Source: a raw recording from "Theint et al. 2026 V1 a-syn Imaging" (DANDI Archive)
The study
Lewy body dementias involve alpha-synuclein aggregates in cortical neurons and impaired visual perception. Thy1-jRGECO1a mice received alpha-synuclein pre-formed fibrils, which seed aggregates, or a control solution in primary visual cortex (V1), and were imaged awake through a cranial window over the following months.

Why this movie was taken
It is one of many sessions collected to measure spontaneous and visually evoked activity. Here the head-fixed mouse faces a black screen, 3 months after injection; the file does not say which injection it had. Two-photon imaging of upper V1 layers shows jRGECO1a, a red calcium indicator that brightens in active neurons and their processes; it does not report aggregates. Left: fluorescence. Right: dF/F against each pixel's 30th percentile in this clip, 0% black to +77% white; faint flickering grain is photon noise. Raw rate 10 Hz, 4 frames averaged, so 0.4 s per frame; 59.6 s excerpt of a 3000-frame recording. Pixels 1.1 µm, each panel about 410 µm wide. Frames are rigidly aligned, but motion in depth remains; bleaching is uncorrected. The excerpt was not chosen for its content and may be uneventful.

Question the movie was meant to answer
What spontaneous activity occurs in this field without visual stimulation, where and when?

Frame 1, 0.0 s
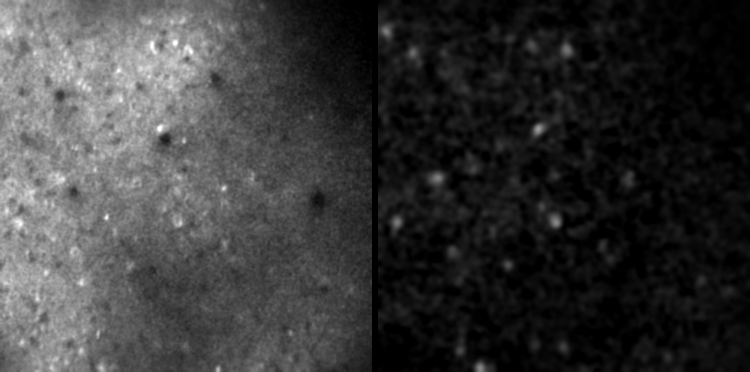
These are neurons in the upper layers of mouse V1, embedded in a dense felt of dendrites and axons, the neuropil. Thy1 typically drives expression mainly in excitatory pyramidal cells. When such a cell fires, calcium enters through voltage-gated channels and binds jRGECO1a, which brightens quickly and fades over roughly a second or less as calcium is cleared, so the signal follows spiking with a lag. In other awake mice, V1 stays active without patterned input, driven by recurrent cortical circuits, thalamic input and shifts in arousal or movement. This session samples that internally generated activity; seeded alpha-synuclein could alter it, but the injection is unknown and aggregates are not reported.

At this moment activity is sparse. About a dozen soma-sized spots, roughly 10–15 µm across, stand modestly above baseline and are scattered rather than clustered, while the neuropil between them is quiet, arguing against a population-wide event. One coincides with a ring-like cell, as expected if the indicator is kept out of the nucleus, and another with a bright body beside a dark round profile, probably a vessel in cross-section. A single frame cannot show whether these cells are rising or decaying. The dim corner, probably shadowed by an overlying vessel or the window edge, could hide active cells.

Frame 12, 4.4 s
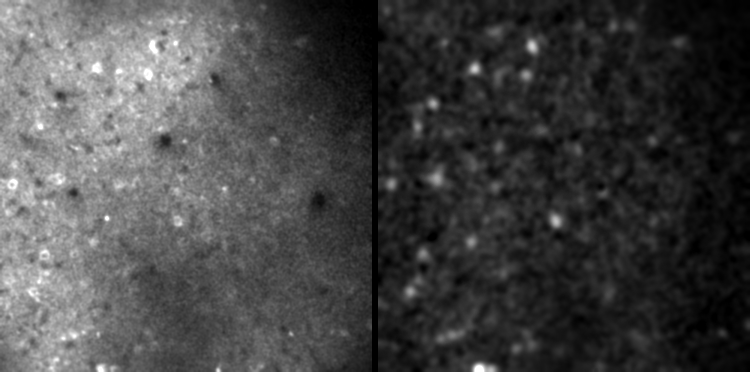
Spontaneous firing passes among different sets of neurons, with brief rises in shared drive. One central cell, quiet at the start, is near or at the display limit by 0.4–0.8 s while its neighbours and the neuropil stay dim, so it probably fired a burst of spikes. It stays strongly raised through 2.0 s and is nearly lost by 2.8 s. In other Thy1-jRGECO1a mice, V1 signals halve within about 0.2 s of the last response peak [PMC6181368], so this cell probably kept firing rather than clearing calcium slowly. The bright body beside the vessel has also faded by 1.2 s, consistent with a decaying transient.

From 1.6 to 2.4 s more somata and the neuropil brighten modestly, subside by 3.2 s, then rise again to 4.4 s with some forty scattered cells. That pairing suggests weakly synchronized synaptic input, perhaps linked to arousal. Depth motion clouds the first rise: small constant specks, probably indicator trapped in lysosomes and insensitive to calcium [PMC4846379], dim by about a quarter at 2.0 s. They are close to normal at 4.4 s, so the second rise is more secure. A cell among the upper group peaks at 2.4 s and brightens again at 4.4 s, and the central ring-like cell active at the start also returns. A soma at the lower edge is modestly lit at the start and stays saturated from 0.4 s onward, suggesting sustained or repeated firing.

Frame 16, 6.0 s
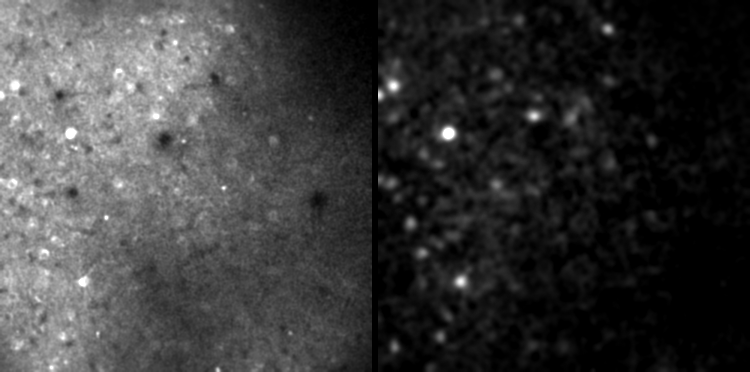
The shared rise at 4.4 s gives way to strong firing in a few neurons, then to a partly different set. By 4.8 s six well-separated somata reach or approach the display limit, among them the central ring-like cell, a left-edge cell, one below it, and an upper-left cell that was barely lit 0.4 s earlier. They peak close together but do not start together: the ring-like cell has been climbing since 3.6 s, and the left-edge cell and the one below it since 4.4 s. Common input during the shared rise could recruit them at different latencies, but so few cells could coincide by chance.

Their time courses then diverge. The central cell is weak by 5.6 s and the left-edge cell by 6.0 s, as expected for calcium clearance after a brief burst. The upper-left cell stays saturated throughout, so it probably keeps firing. The lower-edge soma steps down from 4.8 s and is lost by 6.0 s, so its long episode ends as a graded decline.

From 5.6 s, new cells brighten near the upper-left edge and just above the central vessel, and a lower-left cell strengthens at 6.0 s. Neuropil meanwhile dims, especially away from the active cells, while the constant specks hold their brightness, so shared drive probably wanes while individual cells keep firing.

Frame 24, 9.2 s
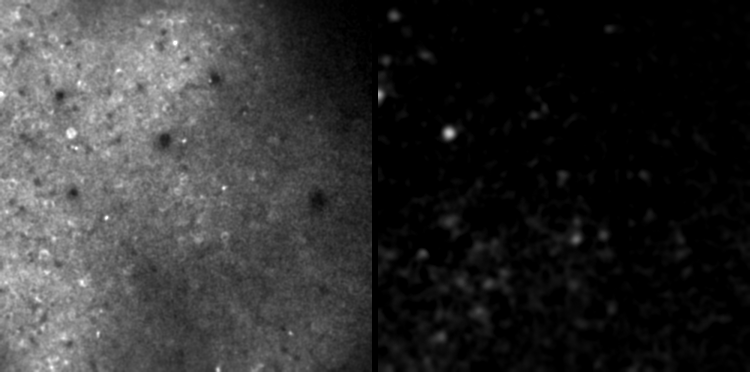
Activity keeps passing between individual neurons, with one brief shared rise near the end. The long-saturated upper-left cell is already fading at 6.4 s and is lost by 7.6 s, as expected when calcium is cleared after firing stops. It is bright again at 8.8 s, so it probably fires in repeated bursts separated by a second or two of silence. Other cells peak in turn: the one just above the central vessel is strong until about 6.8 s, one near the upper edge peaks around 7.2 s, and a ring-like cell below the centre at 8.0 s, largely faded by 8.8 s. A left-side cell is strong at 6.4 s, weakens, then recovers by 8.0 s. These staggered peaks suggest largely cell-specific drive.

At 8.8 s about thirty somata and the neuropil, most clearly in the lower half, brighten together. By 9.2 s that signal has gone and the upper-half neuropil has darkened below its usual level. The constant specks keep their full brightness, so tissue movement does not explain the loss; shared input has probably dropped, and 0.4 s is long enough for much of this indicator's signal to clear.

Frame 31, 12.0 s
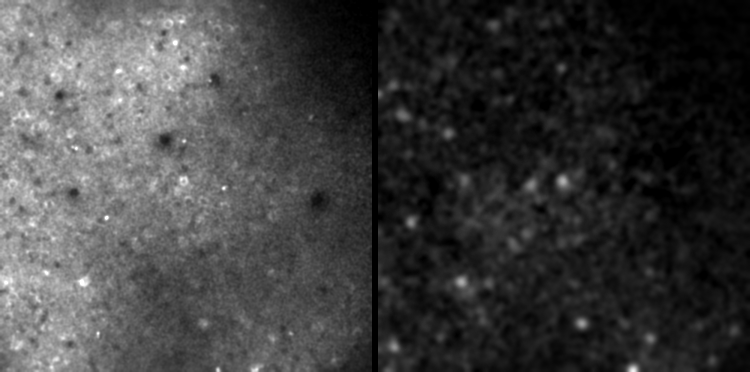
Neurons keep taking turns firing, through a brief network lull at 10.0 s, and the interval ends with a modest, broad rise in activity. The upper-left cell peaks again at 9.6 s and is faint by 10.4 s, extending its record of repeated bursts. Briefer transients follow elsewhere: in upper-left and upper-edge cells at 9.6 s, two cells below the centre at 10.4 s, one of them the ring-like cell that burst at 4.8 s, and a left-edge cell that is strong at 11.2 s and weak by 11.6 s.

At 10.0 s nearly all signal vanishes, then partly returns 0.4 s later. The neuropil drops about 9% below its typical level, while the constant specks and vessels look unchanged. The plane has therefore probably held, and this is more likely a short lapse in population activity than a loss of focus; jRGECO1a in Thy1 mice decays fast enough to follow it [PMC6181368].

From 11.6 to 12.0 s the neuropil brightens, most clearly around the centre, and scattered somata join. They include a second ring-like cell, about 45 µm from the first and last clear at 9.6 s, and cells lower down. This resembles the earlier shared rises and probably reflects weakly synchronized input.

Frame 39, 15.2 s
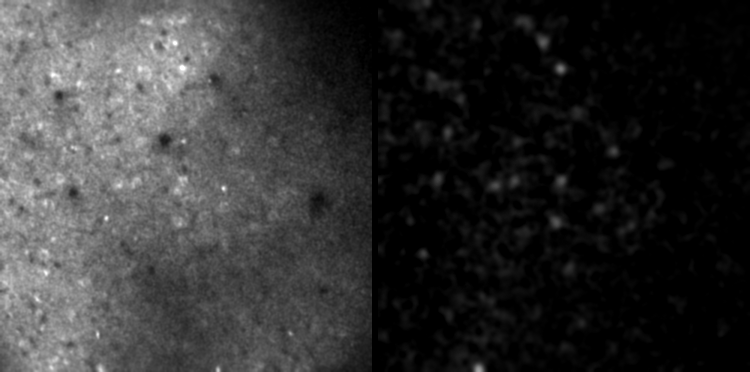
Neurons keep firing in turn, while the shared rise from 12.0 s strengthens and lingers in the neuropil until about 14.0 s. The ring-like cell active at 12.0 s fades, is lost by 12.8–13.2 s and approaches the display limit again at 14.4–14.8 s. The upper-left cell that burst repeatedly before 10 s brightens at 12.4 s, is weak by 13.2 s and saturates at 13.6 s. Both probably fire separate bursts rather than one long one.

Farther up on the left, one soma saturates at 13.2 s. Its neighbour, some 15 µm away, appears at 13.6 s and outlasts it, still bright at 14.8 s. Shared local input or a connection between them could explain this, but one sequence cannot distinguish either from chance. The ring-like cell below the centre flares at 12.8 s, and single cells at the upper and left edges peak briefly around 13.2 and 14.0 s.

After 14.0 s the neuropil declines in steps, right side first, and by 15.2 s most somata weaken too. A fall spread over more than a second fits waning shared drive. The constant specks dim only slightly at 15.2 s, so movement in depth probably adds little.

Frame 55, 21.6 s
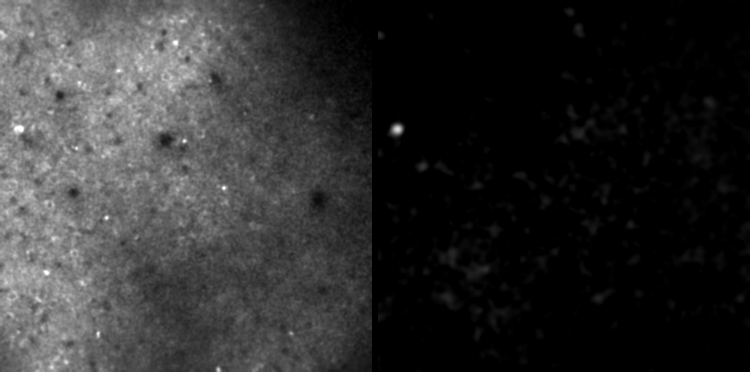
Firing picks up again in scattered neurons, then thins to a network-wide lull before one strongly active cell stands out. At 16.4 s modestly bright somata are spread through the upper field, with another at lower left. By 17.2 s a partly different set is stronger, including the cell touching the central vessel, one at the left edge and a pair below the centre. Upper neuropil brightens too, so weakly shared input probably accompanies cell-specific firing. Most of these cells are lost by 18.4 s.

At 18.8 s a small shared rise brings a lower-left cell close to the display limit, and an upper-edge cell saturates at 19.2 s. The central cell that burst at 0.8 s is back at 18.8 s and its close neighbour joins at 19.2 s; both are fading at 19.6 s while the surrounding neuropil goes dark. Local shared input or chance could explain the pair.

At 20.4–20.8 s neuropil is raised across the upper and left field but not at lower right. Slight depth motion may contribute at 20.4 s, but the constant specks are at full brightness at 20.8 s, so this looks like uneven recruitment. At 21.2 s signal is lost almost everywhere with focus held, the deepest lull so far.

By 21.6 s the left-edge cell is bright again, after peaks at 17.2 and 18.8 s, so it probably fires a third burst.

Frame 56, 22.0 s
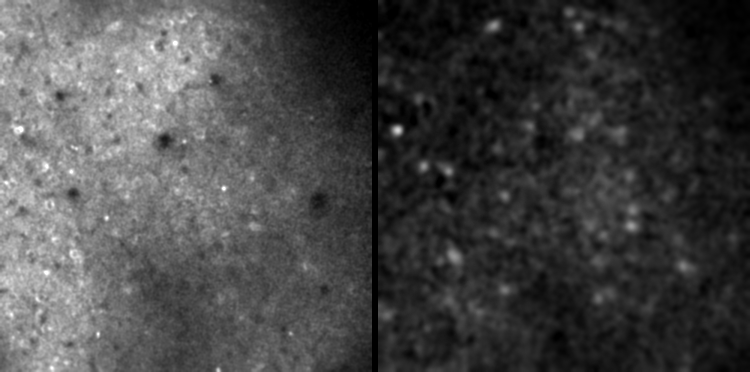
Within 0.4 s the field goes from near-silence around one active cell to a broad rise, the steepest so far. Neuropil brightens almost everywhere outside the dim corner, by about 15% on average and most strongly toward the right, and some fifty scattered somata stand out, including a close pair right of centre, an elongated cell at lower left and another at lower right. A shared burst of synaptic input could do this, since jRGECO1a can rise within one frame, and none of the newly bright cells nears the display limit, so each probably fired little.

The imaged plane appears to have held. The constant specks, the vessels and the thin dark branch beside the upper vessel look the same before and after, so refocusing does not account for the rise. In other mice, V1 neuropil signals are also coherent over at least 200 µm and much more so than those of individual cells [PMC5519560], probably because neuropil pools input shared by many neurons. The left-edge cell remains bright in both frames, so its burst began before the shared rise.

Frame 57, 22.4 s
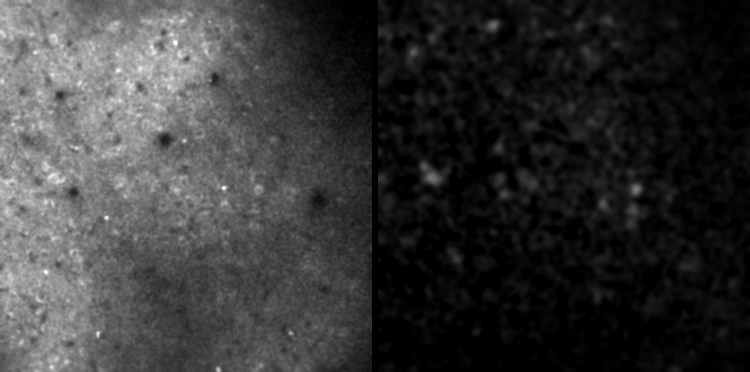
The broad rise ends within 0.4 s, probably because the shared input was brief. Neuropil falls back close to its typical level across the field, most deeply in the lower left. The constant specks and vessels keep their brightness, so the plane has probably held. A loss this fast is compatible with calcium clearance: in other Thy1-jRGECO1a mice, V1 signals halve in roughly 0.1–0.2 s [PMC6181368]. The left-edge cell, bright for two frames, drops to a trace even in raw fluorescence, as expected if it simply stopped firing.

Activity meanwhile passes to other cells. Ring-like somata on the left, below the left-edge cell, brighten from baseline in raw fluorescence, so they have probably just fired. The upper-edge cell remains lit though dimmer, and the elongated lower-left cell is down to a trace. Right of centre the earlier pair weakens while a cell just above it brightens. Neighbouring cells rising and falling in opposite directions in one frame also argues for individual firing rather than a common change of focus.

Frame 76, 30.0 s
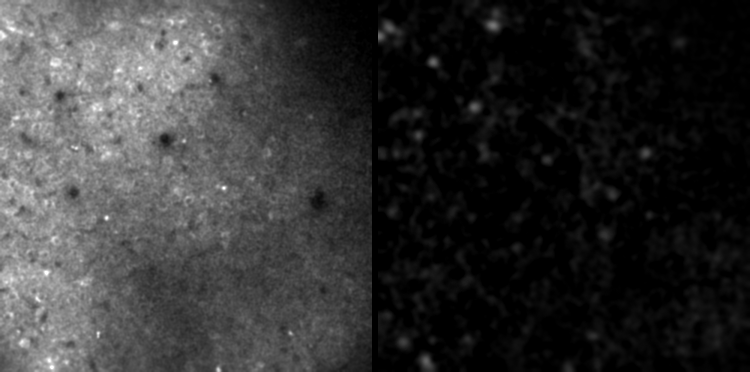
Firing thins to a few cells, swells twice into many-cell rises, and ends sparse. At 23.6 s the neuropil is dark while several separated somata stay lit. By 24.8 s the neuropil has brightened and somata at the left, upper edge and lower left join, some near the display limit. The constant specks do not change, so shared synaptic input is a better explanation than refocusing.

Firing is clearest in two cells. The one just above the earlier pair right of centre, modestly lit at 22.4–23.6 s, approaches the display limit at 24.4–24.8 s and is lost by 25.2 s. A lower-left soma, absent at 25.6 s, climbs from 26.0 s, nears the limit at 26.4 s while most of the field is weaker, and is gone by 27.6 s. Each probably fired its own burst.

Nearly all signal is lost at 28.4 s, and the right side is still quiet at 28.8 s. A second rise follows at 29.2–29.6 s, with neuropil and about twenty modest somata, led by upper-edge and left-side cells. By 30.0 s only scattered modest cells remain, with little neuropil recruitment. Through this sequence the specks hold steady too, so the network itself probably quietens and recovers within about a second.

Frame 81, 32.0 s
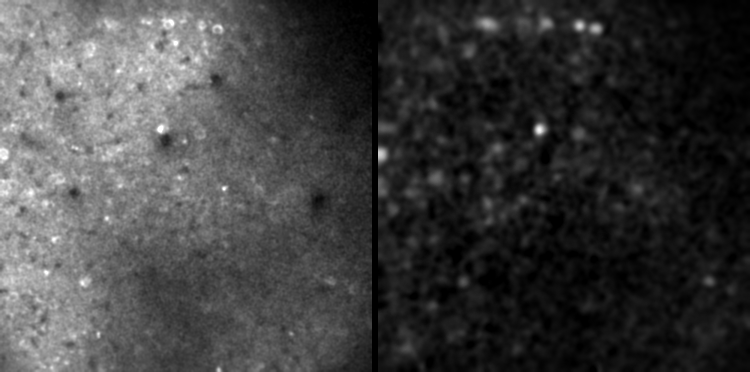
The neuron touching the central vessel produces the clearest response here, and other cells join as the interval ends. It is indistinct at 30.4 s, appears at 30.8 s, strengthens at 31.2 s and stays strong at 31.6–32.0 s. Its raw fluorescence climbs while the adjacent vessel stays sharp, so calcium probably builds up during continued firing. The same neuron was fading at the start of the excerpt and bright at 17.2 s, so it fires recurrently. The cell active above the vessel at 6.4 s is another neuron, some 15 µm away.

A ring-like left-edge cell becomes bright at 31.6 s and persists, while one right of centre is bright only at 30.8 s, which fits a short burst.

An upper-edge pair brightens at 30.8 s, weakens, then returns at 32.0 s with two neighbours along the same edge, as neuropil brightens broadly and some thirty somata join. Shared input is the likely cause. The constant specks are only slightly dimmer at 32.0 s, so movement in depth probably adds little. The same small dimming at 30.4 s, when the left darkens while faint signal remains on the right, leaves a slight tilt possible there.

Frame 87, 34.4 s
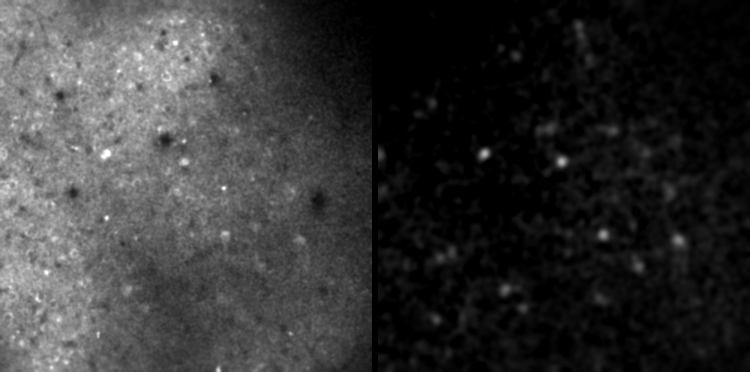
Firing passes from the upper- and left-edge cells to neurons around and below the centre, with another shared rise on the way. The neuron touching the central vessel ends its burst: its signal steps down from 32.0 to 33.2 s and is lost by 33.6 s while the vessel stays sharp, as expected when firing wanes and calcium is cleared. The upper-edge group also fades by 32.8 s, but one member then saturates at 33.2–33.6 s while its neighbours stay dim, so it probably fires its own burst. A ring-like lower-left cell stays lit from 32.4 to 33.6 s, and the left-edge cell dips at 32.4 s and peaks again at 32.8 s.

At 33.6 s neuropil is raised across the field with about twenty somata. From then another cell near the vessel, just below it, brightens and persists. The ring-like soma below the centre, which flared at 8.0 and 12.8 s, appears abruptly at 34.0 s and is already weaker at 34.4 s, suggesting another short burst.

At 34.4 s neuropil darkens deeply at upper left while modest somata appear at lower right. The constant specks stay at full brightness, so this looks like a shift in which cells are active rather than tilt.

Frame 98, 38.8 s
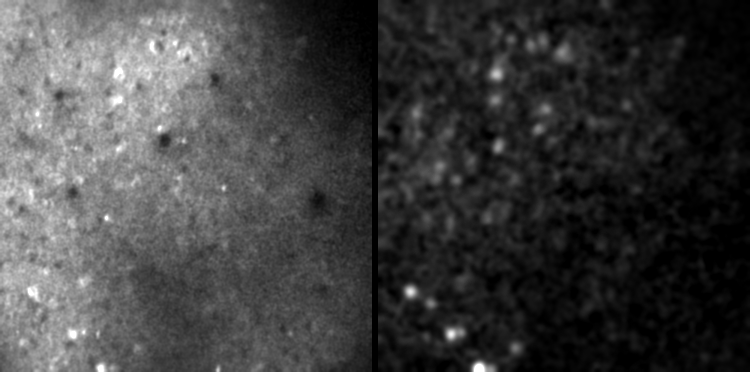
Firing thins out, stops almost everywhere for a moment, then recovers as a many-cell rise, strongest at lower left. By 35.2 s the cell just below the central vessel and another to its left are lost, as are the lower-right newcomers, so each probably fired only briefly.

The field dims at 35.6 s, partly recovers at 36.0 s, then falls in two steps to its lowest level at 36.8 s, about 13% below typical, losing even upper- and left-edge cells lit at 36.0 s. Left-edge signal is back by 37.2 s. The constant specks do not dim, so focus has held: the population itself probably falls quiet for under a second. The cell left of the vessel is also back at 37.2 s and gone by 38.0 s, possibly a second, weaker burst.

Between 38.0 and 38.8 s, neuropil brightens across the upper and left field, many somata join, several lower-left cells approach the display limit and the lower-edge soma saturates. Shared input, perhaps linked to arousal, could drive this. Here the tissue does move: the specks dim by about a tenth, the vessel branch blurs and fine rings lose contrast, so depth motion probably contributes. Firing is likelier in the lower-left cells, which outshine surrounding tissue in raw fluorescence, but refocusing could also reveal them.

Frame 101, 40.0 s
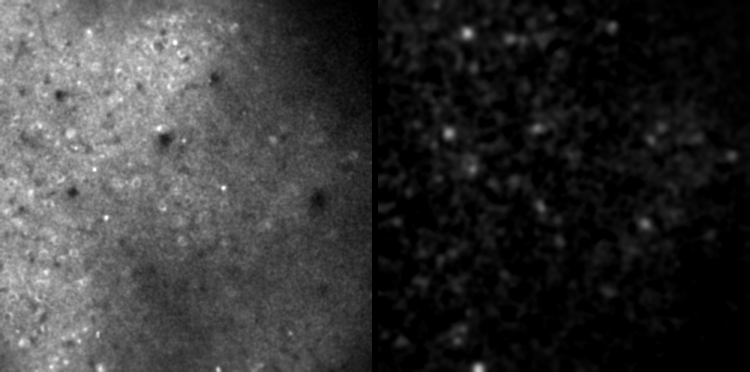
The many-cell rise breaks up, and activity passes to a few neurons before becoming sparse and modest by 40.0 s. At 39.2 s the neuropil is still raised and scattered upper-left somata and a close upper-edge pair join; the constant specks have almost recovered, so weakly shared input probably lasts that long. One left-side neuron gives the clearest response: it is near the display limit at 39.2–39.6 s and weaker but still visible at 40.0 s, as expected for a short burst followed by calcium clearance. It is the upper-left cell that burst repeatedly between 4.8 and 13.6 s, so it has fired again after a long, mostly quiet spell. Another upper-left soma, also active around 4.8 s, strengthens to a peak at 39.6 s.

At lower left, one bright ring drops to a trace by 39.6 s while a different ring brightens above it and is lost by 40.0 s. Both changes are fast, but this indicator can follow them, and focus is nearly normal by then, so successive short bursts are more likely than refocusing. The lower-edge soma persists, weakening by 40.0 s.

Right-side neuropil and somata go dark at 39.6 s, then modest cells appear there as the left dims. Remaining tilt could contribute, since the tissue moved at 38.8 s.

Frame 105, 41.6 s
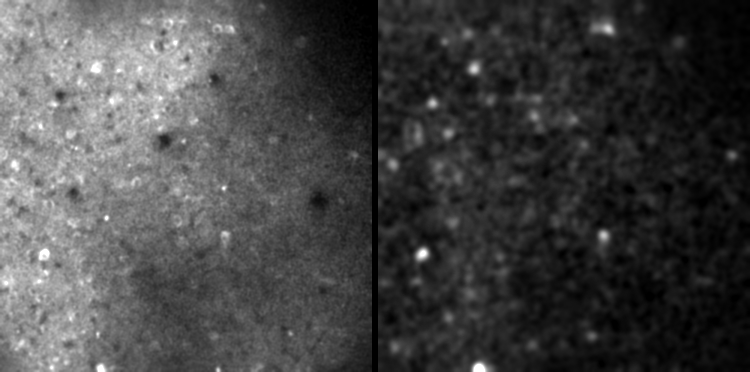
The field nearly falls silent, then returns as a many-cell rise; movement in depth overlaps the start of this but not the peak. At 40.4 s the neuropil has already dimmed with the constant specks almost unchanged, so drive probably dropped. At 40.8 s the specks dim by about a fifth, so the plane has truly shifted, and the faint signal left on the right may partly reflect that. One left-edge neuron stays bright through both frames and is weaker at 41.2 s, as expected for a brief burst followed by calcium clearance.

By 41.2 s focus and neuropil both recover, and an upper-left cell that flashed at 40.0 s comes close to the display limit. It falls by more than half 0.4 s later with focus held, as this fast indicator would after a short burst.

At 41.6 s an upper-edge pair, several left-side cells, a ring-like lower-left cell near the display limit and the ring-like cell below the centre appear together, some fifty somata in all, and neuropil rises further. Specks and vessel branch do not change over this step, so shared input is the likely cause. The lower-edge soma is lost at 40.4–40.8 s and returns brighter at 41.2–41.6 s; its loss began before the shift, so it probably paused and fired again.

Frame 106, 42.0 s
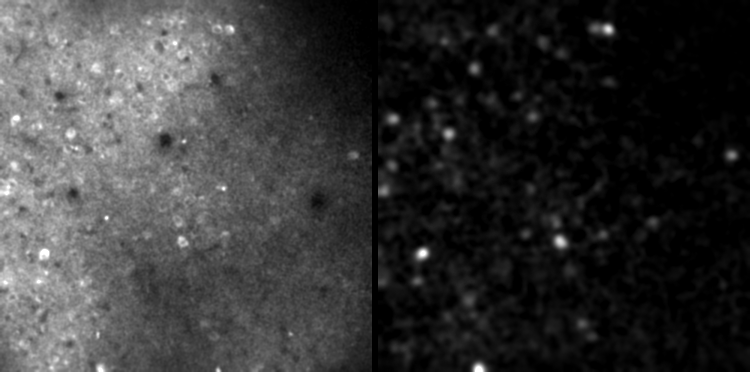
The many-cell rise ends within 0.4 s, leaving a smaller set of active neurons against dark neuropil. One ring-like cell below the centre gives the clearest new response: barely distinguishable at 41.6 s, it now approaches the display limit and stands out in raw fluorescence, as expected if it has just fired a burst. The neuron about 50 µm to its right, bright at 41.6 s, has meanwhile faded to a trace. With the constant specks unchanged, activity is probably passing between separate cells rather than the plane moving from one to the other.

Neuropil dims almost everywhere, most deeply on the right, and two upper-left somata weaken while a left-edge cell appears. Waning shared input is the likely reason, since this indicator clears fast enough to follow it and focus has held. The lower-edge soma, the ring-like lower-left cell and one of the upper-edge pair stay bright through it, so they probably keep firing after the shared drive has gone.

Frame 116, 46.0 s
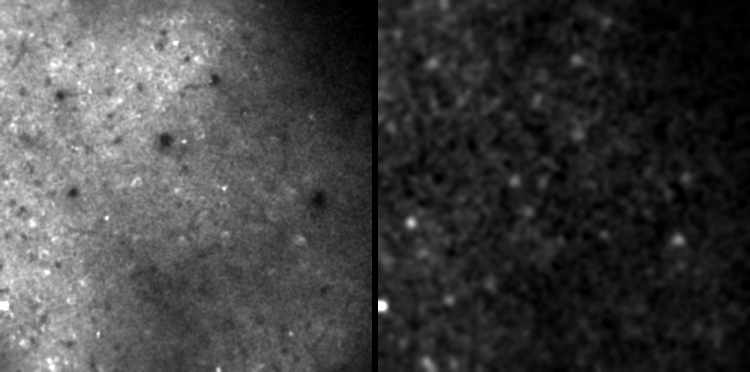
Firing thins to near-silence, then returns as a broad but modest rise. The ring-like lower-left cell steps down from 42.0 s through 42.8 s to a trace at 43.2 s, as expected when firing wanes and calcium is cleared. The cell below the centre is already lost at 42.4 s. A brief depth shift does blur that frame, but the cell is still absent at 42.8 s when focus has returned, so its burst was probably real and short. The lower-edge soma also declines in steps, is a trace by 43.2 s, and flares again at 44.8 s, probably a separate burst.

Left-side cells brighten modestly at 42.8 s and a ring-like upper-field cell at 43.2 s. At 44.0 s almost everything goes dark while the constant specks keep their full brightness, so the population itself probably falls quiet. The central cell that opened the excerpt then lights modestly from 44.8 to 46.0 s.

At 46.0 s neuropil brightens widely, some thirty somata join and a left-edge cell, already rising at 45.6 s, saturates. Specks and vessels are steady from 45.6 to 46.0 s, so shared input is the likely cause.

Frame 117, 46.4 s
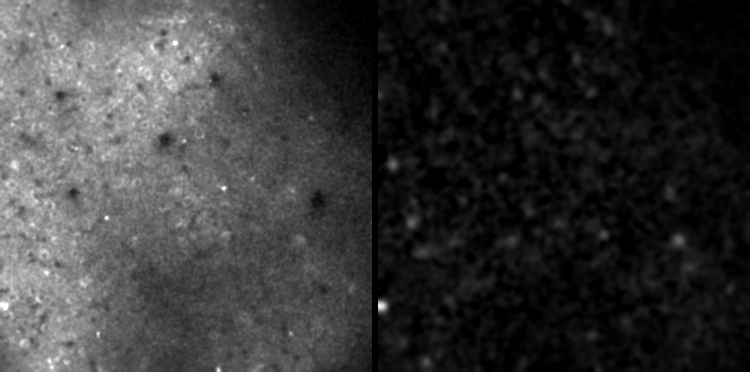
The broad rise subsides within 0.4 s, and the neuropil returns to about its typical level. The modest somata at upper left and the central cell lit since 44.8 s fade to traces or are lost. The constant specks remain bright and the vessels sharp, so the plane has probably held and a brief shared input has probably ended. Ring-like somata are easier to see in the upper field now that the neuropil around them is dimmer.

The saturated left-edge cell stays bright in raw fluorescence, and a right-side soma weakens only modestly, so both probably continue firing or still hold calcium. A left-side neuron that was bright at 46.0 s has lost about half its signal, which fits clearance after a short burst.

